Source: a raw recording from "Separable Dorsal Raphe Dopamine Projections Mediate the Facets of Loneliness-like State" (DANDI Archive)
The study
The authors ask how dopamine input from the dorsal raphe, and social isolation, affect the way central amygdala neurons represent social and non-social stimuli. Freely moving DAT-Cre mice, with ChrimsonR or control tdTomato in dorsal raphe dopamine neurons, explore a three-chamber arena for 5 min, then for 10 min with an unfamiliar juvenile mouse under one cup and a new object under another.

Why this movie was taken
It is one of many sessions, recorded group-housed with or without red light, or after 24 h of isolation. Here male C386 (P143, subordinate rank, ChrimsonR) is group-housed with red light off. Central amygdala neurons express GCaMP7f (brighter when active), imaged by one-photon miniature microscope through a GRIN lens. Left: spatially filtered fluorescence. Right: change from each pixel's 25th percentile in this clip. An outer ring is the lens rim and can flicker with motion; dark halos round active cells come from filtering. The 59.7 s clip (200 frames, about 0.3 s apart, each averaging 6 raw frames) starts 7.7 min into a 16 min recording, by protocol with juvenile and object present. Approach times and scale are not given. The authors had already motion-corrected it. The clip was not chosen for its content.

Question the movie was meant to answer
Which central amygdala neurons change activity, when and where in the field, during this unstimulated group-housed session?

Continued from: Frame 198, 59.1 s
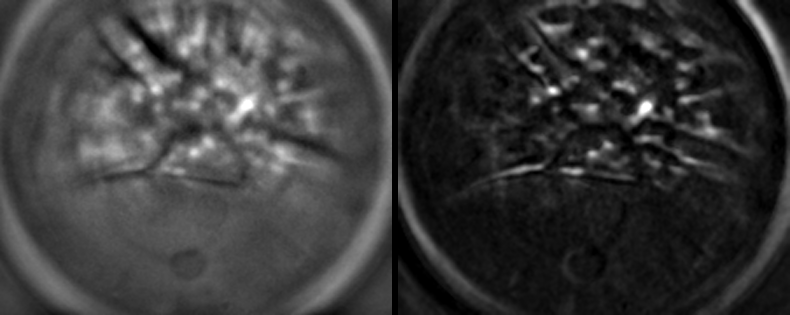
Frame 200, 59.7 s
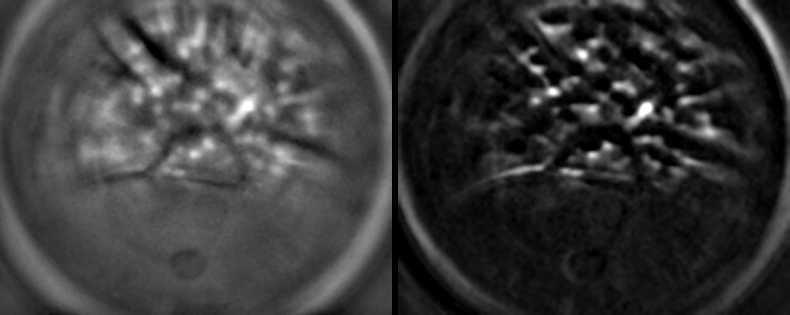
The amygdala cells keep their places and most of their relative strengths to the end of the clip, so no neuron clearly starts or stops firing in this last 0.6 s. The main change is between the cells: at 59.4 s, and more strongly at 59.7 s, the arch, the right-hand vessel and many gaps among the spots darken together, while the spots themselves change little. Local GABAergic inhibition is a poor explanation because vessels join in. The tissue slides slightly further down over these frames, and vessels moving over formerly bright tissue would darken in just this way.

The cell or cells at the upper end of the right-shoulder patch stay bright, extending a plateau that suggests sustained or repeated firing, and the neuron on the lower vessel's edge continues its slow decline. The one above the patch edges upward again, too little to call a new episode. Without approach times, nothing links any of them to the juvenile or object.

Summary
Central amygdala neurons, mostly GABAergic, inhibit one another and project to downstream targets that shape responses to threat, reward and social cues. In other work, dorsal raphe dopamine input, with co-released glutamate (PMC4752823), acts on such circuits; here it was not driven. GCaMP7f reports their calcium. Movement of the brain against the lens, almost entirely along one axis, produced most of the obvious change: soma-sized spots stood out when the tissue lay low (0–3, 29.4–31.8 and 54–59.7 s), and vessels gained bright bands when it was raised (9–15.6, 18.9–20.7 and 42.6–48 s). When each cell is followed with the tissue, about ten sites brighten or dim separately, for one to many seconds, with no sign of a population volley. In another session from this mouse, with steady tissue, six of the main sites fluctuate at the same places relative to the vessels, which supports their being neurons.

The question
Cells changed in sequence. Just above the patch at the arch's right shoulder, one peaked at 20.4 s and again near 25.8 s, then decayed. The patch's lower end rose gradually from about 18 to 36 s, then declined. A cell across the oblique vessel rose at 28.5–30.9 s; one above the patch at 31.5–35.7 s, halving by 42 s. The cell at the lower end of the oblique vessel rose three times, at about 19–22, 37–39 and 53–55 s. During the raised hold from 42.6 s, a site outside the arch's left limb climbed until 48.6 s, and the patch's upper end rose from 44 to 54 s and stayed high. The clearest single transient was on the lower vessel's upper edge: small at 43–44 s, large from 52.8 s, peaking at 54.6 s and halving by about 59 s. Changes before 16 s are weaker. Nothing can be tied to the juvenile, object or endogenous dopamine.

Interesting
1. The larger episodes last several seconds, far longer than one GCaMP7f transient, so these cells probably fire in sustained trains. I am fairly confident of the slow signals, less of the firing. Electrophysiology, or a faster indicator, would test it.

2. Two sites about one soma width apart take opposite courses: the one just above the patch fades while its neighbour rises (about 30–36 s). Local inhibition is possible, but chance is as likely in one minute. Confidence is low. Correlations over the whole session, and blocking GABA-A receptors, would test it.

3. The brain moves by up to nearly three soma widths relative to the lens, and about one soma width remains in the corrected movie. Its link to behaviour is unknown. Synchronised video, head accelerometry and a calcium-independent reference would show whether movement mimics stimulus-locked activity.

